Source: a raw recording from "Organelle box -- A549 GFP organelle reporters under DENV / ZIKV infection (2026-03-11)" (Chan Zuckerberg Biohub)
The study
Live A549 human lung adenocarcinoma cells, each well carrying one GFP-tagged organelle marker, were imaged in 3D on a spinning-disk confocal in two uninfected wells, one Dengue-virus well and one Zika-virus well. With this marker there are 17 uninfected, 9 Dengue and 9 Zika fields; fields of one well may overlap and are not independent replicates.

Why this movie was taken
It is one uninfected control field, from well A6, for comparison with the infected wells. Left panel: GFP-tagged GOLGA2, a marker for the Golgi apparatus, as the archive's maximum projection, which may not span the full cell depth. Right panel: label-free phase of the same field, one plane, reconstructed from brightfield. Both are grey; 0.353 µm per pixel. There are only 4 frames, at 0, 6, 12 and 18 h after the first; cells can move, divide or detach unseen between them. Fluorescence is shown reduced in size, with gamma 0.7 and fixed contrast, and the brightest parts can saturate. Bleaching, drift and focus are not corrected. No nuclear, membrane or infection channel is shown. The field was not chosen for what it shows and may be uneventful.

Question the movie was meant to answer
What do the GOLGA2 signal and the cells look like over 18 h without virus?

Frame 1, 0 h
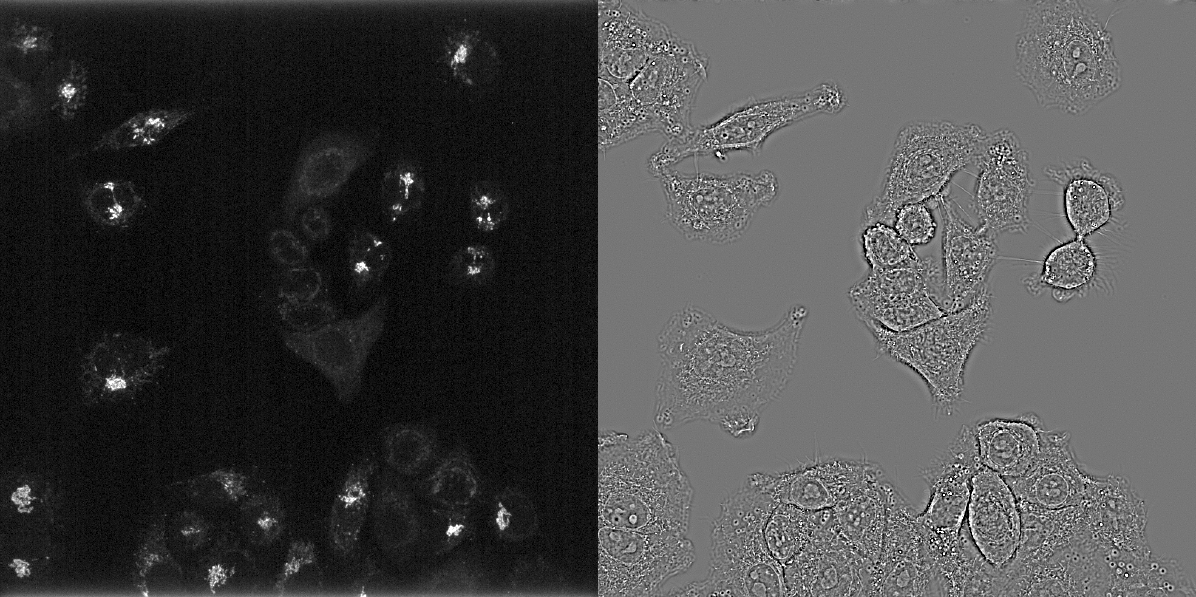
These A549 lung carcinoma cells carry GFP-tagged GOLGA2 (GM130), a matrix protein on the cis face of the Golgi that helps tether incoming vesicles and link stacks into a ribbon. In interphase mammalian cells, microtubules and dynein normally gather that ribbon beside the nucleus, near the centrosome; at mitosis it disperses, then reassembles in each daughter. Flaviviruses mature through the secretory pathway, so this uninfected field shows how much Golgi shape and cell number vary without virus.

The cells are subconfluent, spread and adherent, in islands with free space between them. Most labelled cells hold a compact juxtanuclear Golgi, but some have looser clusters, and one has two masses joined by a strand, so a divided-looking Golgi already occurs here without virus. Two rounded cells joined by a thin bridge and fringed with retraction fibres are sister cells finishing division. Each has bright GOLGA2 in two main groups, one facing the bridge and one on the far side, which fits the known late-division pattern of one Golgi element near the midbody and one near the centrosome (PMC5879097).

Six cells in the central island, two of them small, rounded and perhaps recent sisters, have only faint cytoplasmic or nuclear-rim signal; a few in the lower sheet and upper-left island look similar. They probably express little or no tagged protein, the haze being background or autofluorescence; a dispersed Golgi is less likely, since most of them are spread and look healthy in phase.

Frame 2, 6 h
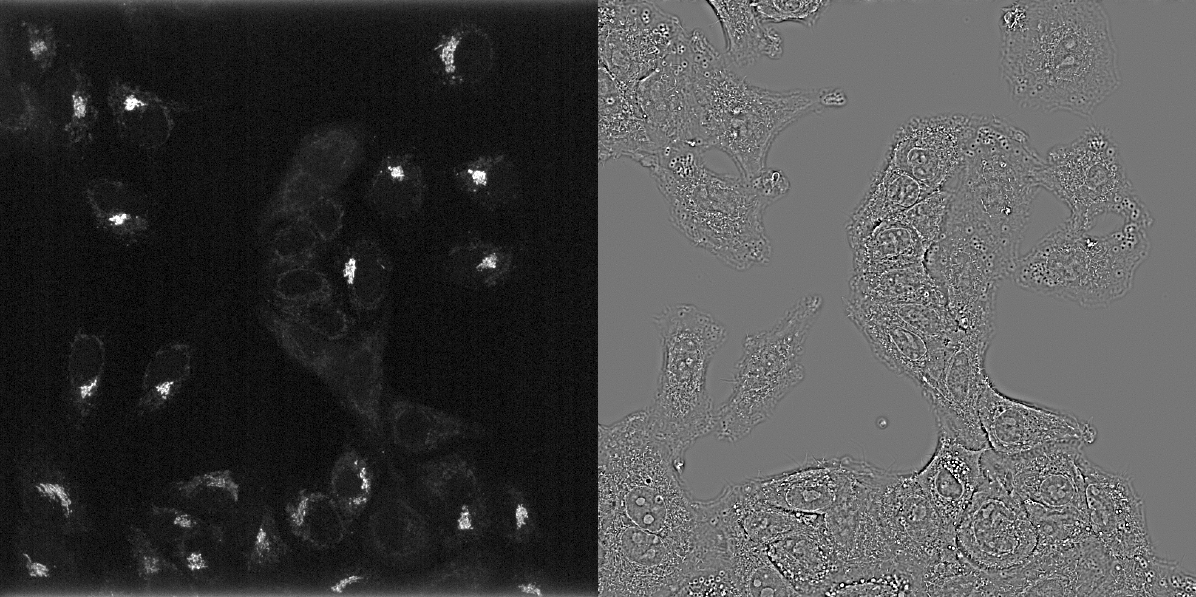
Over these six hours the cells move on from division and spread, and several labelled cells gather a loose Golgi into one mass. The sister cells have flattened, and each now has one compact juxtanuclear GOLGA2 mass, its spread (root-mean-square radius) down from about 3-4 to 2 µm, which supports the earlier reading of a Golgi rejoining after mitosis. The cell with two masses joined by a strand, the elongated cell with scattered clusters and two cells in the central island have also become more compact. Dynein-driven clustering and membrane fusion probably underlie this; some of these cells may also have divided recently. Tightening is not general: the isolated upper-right cell and a lower-sheet cell now hold their Golgi as longer arcs along the nucleus.

Where one large cell lay alone at the lower left, there are now two smaller ones with similarly sized Golgi. It probably divided and shared its Golgi between daughters, though mitosis fell between frames and one cell could have migrated in.

The central island has spread to meet the lower sheet, and its two small rounded cells have flattened. It now holds about eight weakly labelled cells instead of six, with two nuclei at its top and two at its bottom where there was one each, so both end cells probably divided. None of these cells shows a bright Golgi, which favours low expression over mitotic dispersal, since that would have reversed by now.

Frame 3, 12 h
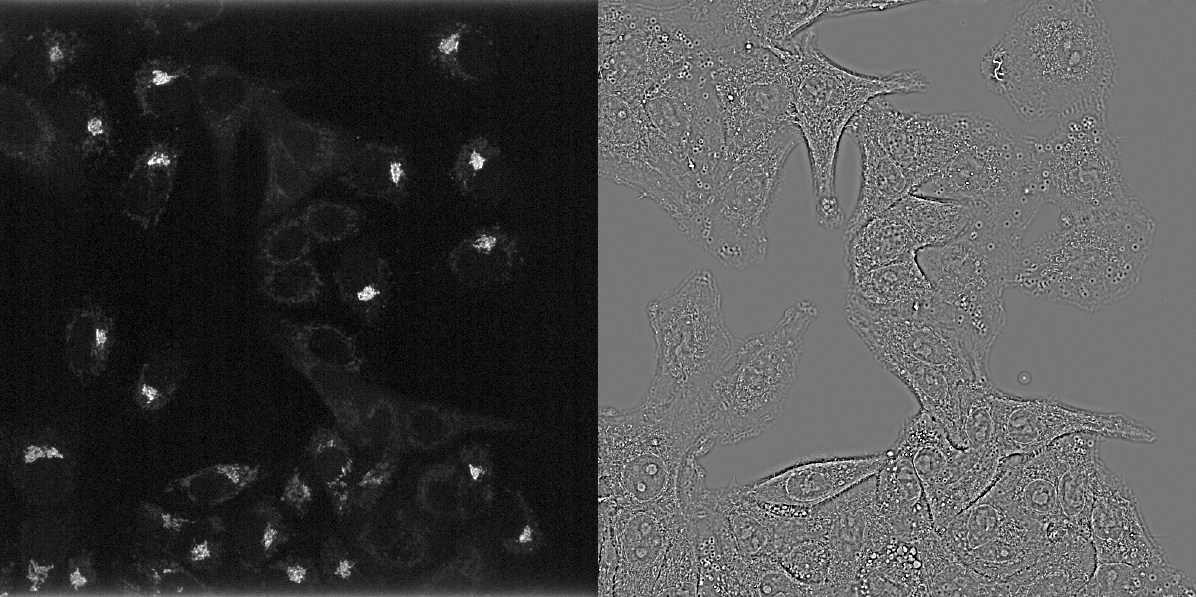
The Golgi stays beside the nucleus but swings around it while the cells crawl and change contacts. In the cell at the lower edge of the upper-left island, GOLGA2 has moved from the free-edge side of the nucleus to the opposite side. It has also shifted in one lower-left cell and in a labelled central-island cell. Centrosome movement or nuclear rotation could do this; neither is visible, and 6 h gaps could hide a swapped neighbour or a division.

Compactness also varies in both directions: that upper-left cell's Golgi now looks broader and more punctate, and a curved ribbon in the lower sheet has given way to fainter clusters strung around the nucleus, while most other labelled cells keep a compact mass.

A weakly labelled, three-armed cell now lies between the upper-left and central islands, probably having migrated there. Weakly labelled cells still lack a bright Golgi. Bright cells share their faint nuclear rim at similar strength, so the rim is probably background or a minor non-Golgi pool; the cytoplasmic haze of some weak cells is stronger than in bright cells and may reflect a thicker body or autofluorescence.

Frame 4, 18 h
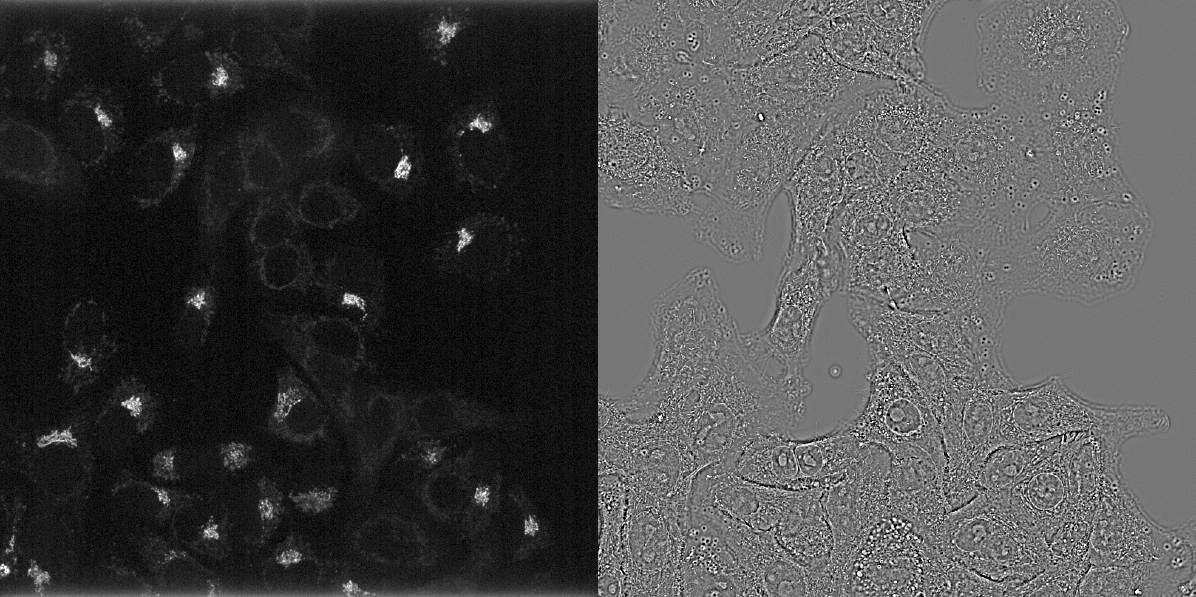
The sheet is closing its gaps by migration and growth, with cells now covering about 82% of the field against 73% six hours earlier, and the clearest Golgi event is a probable division. Where one labelled spindle-shaped cell lay along the upper edge of the lower sheet, two small cells now sit end to end with nuclei close to their shared border and looser GOLGA2 clusters on the outer sides. Reforming Golgi can appear both near the centrosome and near the midbody at cytokinesis (PMC5879097), as in the sisters seen at 0 h; here only outer clusters are visible, so this pair may be at a different stage or may have joined its clusters on the outer side. Mitosis itself fell between frames.

The cell with clusters strung around its nucleus has probably moved up into the gap edge, now holding a reticular Golgi on one side; if so, its scattered state was reversible. Golgi swinging continues in a lower-left cell.

Elongated cells now bridge the upper islands and lower-left cells. One is weakly labelled and may be the former three-armed cell; another has a bright Golgi and unresolved origin. Weakly labelled cells remain without one. Without virus, then, Golgi position and compactness vary, but no field-wide dispersal or obvious cell loss appears.

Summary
GOLGA2 (GM130) marks the cis-Golgi, which microtubules and dynein normally gather beside the interphase nucleus and which disperses at mitosis. At 0 h, subconfluent A549 cells mostly held a juxtanuclear Golgi, some with loose clusters, while two sister cells finishing division each had bright clusters facing toward and away from their bridge. By 6 h the sisters had flattened, each with one compact Golgi. Several other cells had also compacted while a few Golgi lengthened; two smaller cells had replaced a lone large one, and two weakly labelled central cells had become four, probably by division. At 12 h the Golgi had moved around the nucleus in several cells, and some Golgi looked looser. By 18 h migration and growth had joined the upper, central and lower groups, cell cover rising from about 54% to 82%, though open areas remained. Two small neighbours with Golgi on their outer sides probably came from one spindle-shaped cell. Weakly labelled cells never showed a bright Golgi, which favours low expression over dispersal. Mechanisms and most lineages are inferred across 6 h gaps.

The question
The movie answers this partly. Without virus, labelled cells generally keep a bright Golgi beside the nucleus in all four frames, but its compactness and side vary between cells and over time. Looser or divided clusters occur in normal-looking cells at 0 h and again at 12 and 18 h, so a fragmented-looking Golgi in one cell is not by itself evidence of infection. Phase shows cells remaining adherent and filling gaps, with no obvious loss; the sisters at 0 and 6 h give the clearest Golgi recovery. One field, four frames and uncorrected bleaching cannot establish normal rates, intensity trends or any difference from Dengue or Zika wells.

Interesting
1. Weakly labelled cells form most of the central island throughout, and the group probably grew by two divisions before 6 h. Similar cells also lie in the lower sheet, the upper-left island and other uninfected fields, so low labelling is scattered as well as clustered. Local clones that silenced or never carried the tag could explain it; migration or chance is possible. Local grouping is clear, clonality uncertain. Staining endogenous GM130 and genotyping sorted cells would separate low tagging from an abnormal Golgi.

2. Golgi side does not consistently follow the free edge. One lower-left cell's Golgi changes side between 6, 12 and 18 h, whereas the upper-right cell's stays on the same general side. In many wound assays the Golgi faces the gap, but not in all migrating cells (PMC10629497); here polarity may be weak or transient. I am moderately sure of the variation, not its cause. Imaging every few minutes with centrosome and nuclear markers would test it.

3. Round, ring-like bodies are conspicuous near the edges of the flattened sisters at 6 h and remain there later; brighter bodies fill a lower-sheet cell at 12 and 18 h and surround its Golgi. The two may differ in kind or only in focus. They could be macropinosomes, vacuoles, lipid droplets or lamellar bodies. Their presence is fairly clear, their identity unknown. Dextran uptake, neutral-lipid dye and LAMP1 would help distinguish them.

